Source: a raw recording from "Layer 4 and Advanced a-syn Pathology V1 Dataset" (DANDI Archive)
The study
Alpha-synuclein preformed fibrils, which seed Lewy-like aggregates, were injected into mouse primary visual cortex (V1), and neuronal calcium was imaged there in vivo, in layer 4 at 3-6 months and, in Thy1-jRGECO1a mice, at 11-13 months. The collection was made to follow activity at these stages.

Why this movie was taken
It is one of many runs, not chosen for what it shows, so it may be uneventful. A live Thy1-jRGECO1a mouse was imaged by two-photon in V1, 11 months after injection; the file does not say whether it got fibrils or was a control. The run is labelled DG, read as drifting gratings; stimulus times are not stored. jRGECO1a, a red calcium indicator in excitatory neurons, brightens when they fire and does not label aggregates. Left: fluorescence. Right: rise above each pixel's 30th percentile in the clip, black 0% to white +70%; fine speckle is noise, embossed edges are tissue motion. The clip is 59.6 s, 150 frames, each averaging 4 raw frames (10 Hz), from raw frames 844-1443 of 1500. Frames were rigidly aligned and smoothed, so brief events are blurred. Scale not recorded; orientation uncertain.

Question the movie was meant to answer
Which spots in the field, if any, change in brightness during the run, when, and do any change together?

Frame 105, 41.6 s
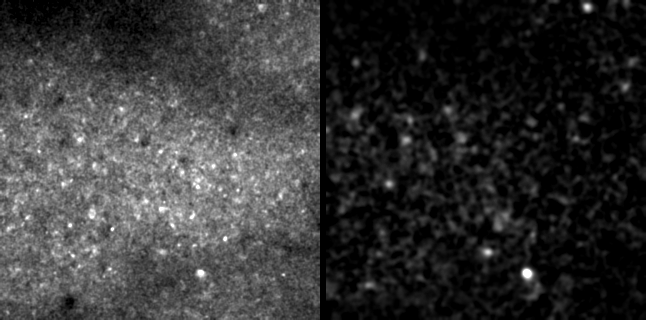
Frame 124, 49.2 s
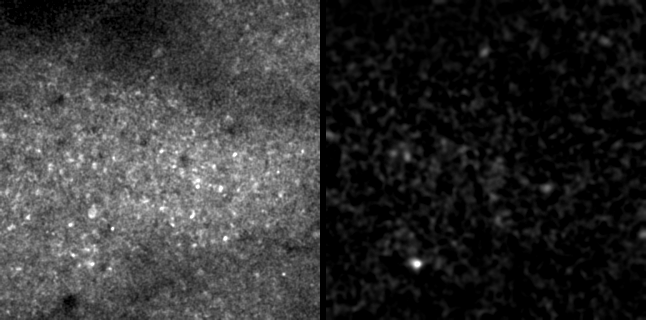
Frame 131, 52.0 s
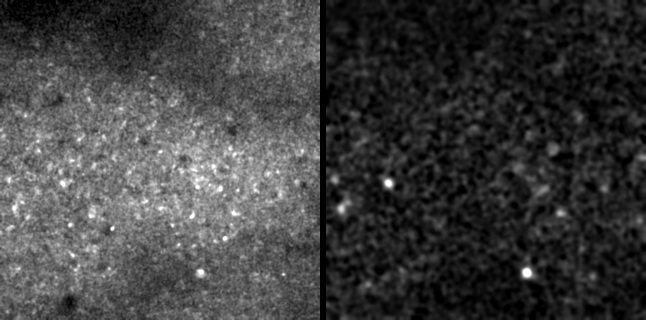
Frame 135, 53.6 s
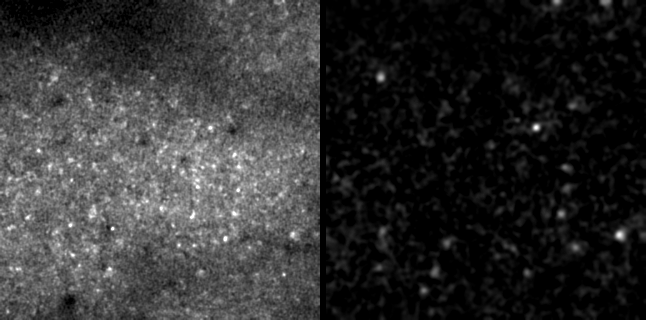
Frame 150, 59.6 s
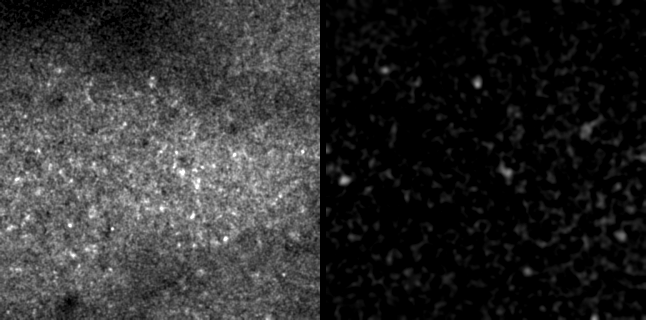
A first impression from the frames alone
A chain of weak puncta appears along the line joining two sources that had just flared together. Seen: at 54.4 s a compact lower body, already faint at 53.6 s, and a more central source are strong together, with one faint spot between them. By 56.0 s the lower body is still raised, the central source has dimmed, and several puncta form an oblique, slightly curved row along much the same line. The background is dark, so the diffuse lift does not create the row. The notes list these as separate scattered sources and do not describe the alignment. Inference: a calcium event may be outlasting the soma along one beaded dendrite or axon, or neighbouring processes may be recruited in turn. Chance alignment of separate cells, or tissue motion, is also possible. If it is one process, two of the 'coactive cells' would be a single neuron.

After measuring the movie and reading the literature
A row of flashing spots, probably aligned by chance
Five spots in one mouse's visual cortex seem to form a chain as they light up, but they start at different times, some flash alone at other times, and a row this long is not rare by chance when so many spots are flashing.

The question is whether a row of weak spots, seen as two brighter sources fade in mouse visual cortex, is one neuron's beaded process or separate cells. Two tests that would settle it, onset times at the unaveraged 10 Hz and recurrence in the rest of the recording, could not be run. What follows rests on one row in one 60 s clip.

The row is there. In frames 140-142 five spots lie on an oblique, slightly curved line from the lower body (P0) to an upper source (P4). Each rises well above noise, and tissue shifts are no more than 0.15 px. But the same seconds are busy: 24 events at 23 sites.

Time separates the spots. P4 and P0 rise first and almost together (half-rise frames 134.9 and 135.3); P1, P2 and P3 follow at 138.2, 139.4 and 140.6. Action-potential calcium reaches the proximal dendrite within milliseconds, and this indicator's half-decay in Thy1 lines is 110-180 ms. The lower four are in order, but the far end fires first, so nothing travels the whole row.

Two of the five also act alone: P1 at frames 65-69 and P3 at 85-86, both with P0 silent. Over frames 1-128 the median pair correlation in the row is -0.10. Against this reading, P3-P4 reach 0.39, above the 95th percentile for any two sites, P1-P4 0.32 and P0-P2 0.27. None approaches the 0.92 between branches of one layer 5 neuron or a published grouping threshold of 0.8.

Chance can make the row. My first shuffle said 34%, but it counted repeat detections; with those merged, 54 of 300 shuffles (18%) hold five or more in line, and 24-31% in wider strips. Rows of five also appear at frames 75 and 91-96. A fainter sixth spot, (132,202), lies near the line below the threshold and was not counted. Five other movies show no excess, but only one has enough events to test.

No process convincingly bridges the gaps. The lift between spots reaches z 2.4, less than at frame 60, though weak tails do point roughly along the row. The line search would have found a continuous 10% line but not a 6% one.

Processing matters. Averaging four raw frames and smoothing over neighbouring ones can make events seconds apart look like one row in a single frame and blurs onsets by about one 0.4 s frame, but cannot create the 2 s lags; spatial smoothing could make spot tails look joined. The clip shows only 600 of 1500 raw frames.

Separate cells are inferred; their drive and this mouse's treatment are unknown. No source paper was found.

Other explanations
(1) One dendrite or axon carrying all five, about 4%. Against: P1 and P3 fire without P0 and onsets differ by seconds. For: weak tails and path lift; a continuous process under about 6-10% dF/F would be missed. (2) A pair within the row, most likely P3-P4 (about 15 px apart), shares a neuron, neuropil or drive, the rest being chance, about 14%. For: r=0.39-0.40, and P4's small rise in P3's event. Against: P4 leads P3 by 2.3 s in the row itself. P1-P4, about 93 px apart, have a similar r, which points to shared drive. (3) Slow stepwise recruitment from P0 to P3, about 2%: four in order, but P4 breaks it, and an ordered four in either direction has 1 chance in 12 before counting the choice of row. (4) Motion or diffuse background, <1%.

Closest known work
Nearest: PMC6974354 (passages read): soma, trunk and tuft of single layer 5 neurons in awake mouse V1; apical branches of one neuron correlate at about r=0.92, almost all tuft events are seen in the soma, about 40% of somatic events fade towards the tuft. Same: V1, calcium, process-versus-soma question. Differs: known reconstructed neurons and GCaMP6; here identities are unknown and P1 and P3 have events without P0.
PMC12121936 (passages read): regions of one neuron should be grouped by high correlation (threshold r=0.8), otherwise one cell is over-counted. This is the first reader's concern; by that rule no pair in the row groups.
PMC6181368 (passages read): Thy1-jRGECO1a lines, V1 gratings, half-decay 110-180 ms.
PMC6664352 (passages read): review; action-potential calcium rises within milliseconds in the proximal apical dendrite.
PMC8643497 (passages read): striatal fibril model, S1, raised whisking-related correlation; no spatial-row analysis in the passages read.
PMC6045568 (abstract opening only): model of slow dendritic calcium waves; a lead only.
Nothing is left as new.

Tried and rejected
The first shuffle counted repeat detections of one spot and overstated chance (34%); the merged version gives 18%. Its 6-spot row at frame 75 included such a repeat. Strip width matters and 9 px is about the narrowest that holds all five; results at 8, 10 and 12 px are given. Path-minus-flank ridge, free line search with injected lines, and local line score: the last is highest at frames 141-142 (0.66), with 0.61 at frames 20 and 29, on a path chosen after the fact. Spot shapes not unusual. Seed maps within frames 130-150 too noisy (field sd 0.31-0.36). First registration failed on a library argument, rerun. Could not be run: unaveraged 10 Hz timing, stimulus alignment, and repeats in the rest of the recording, because none of these data were supplied.

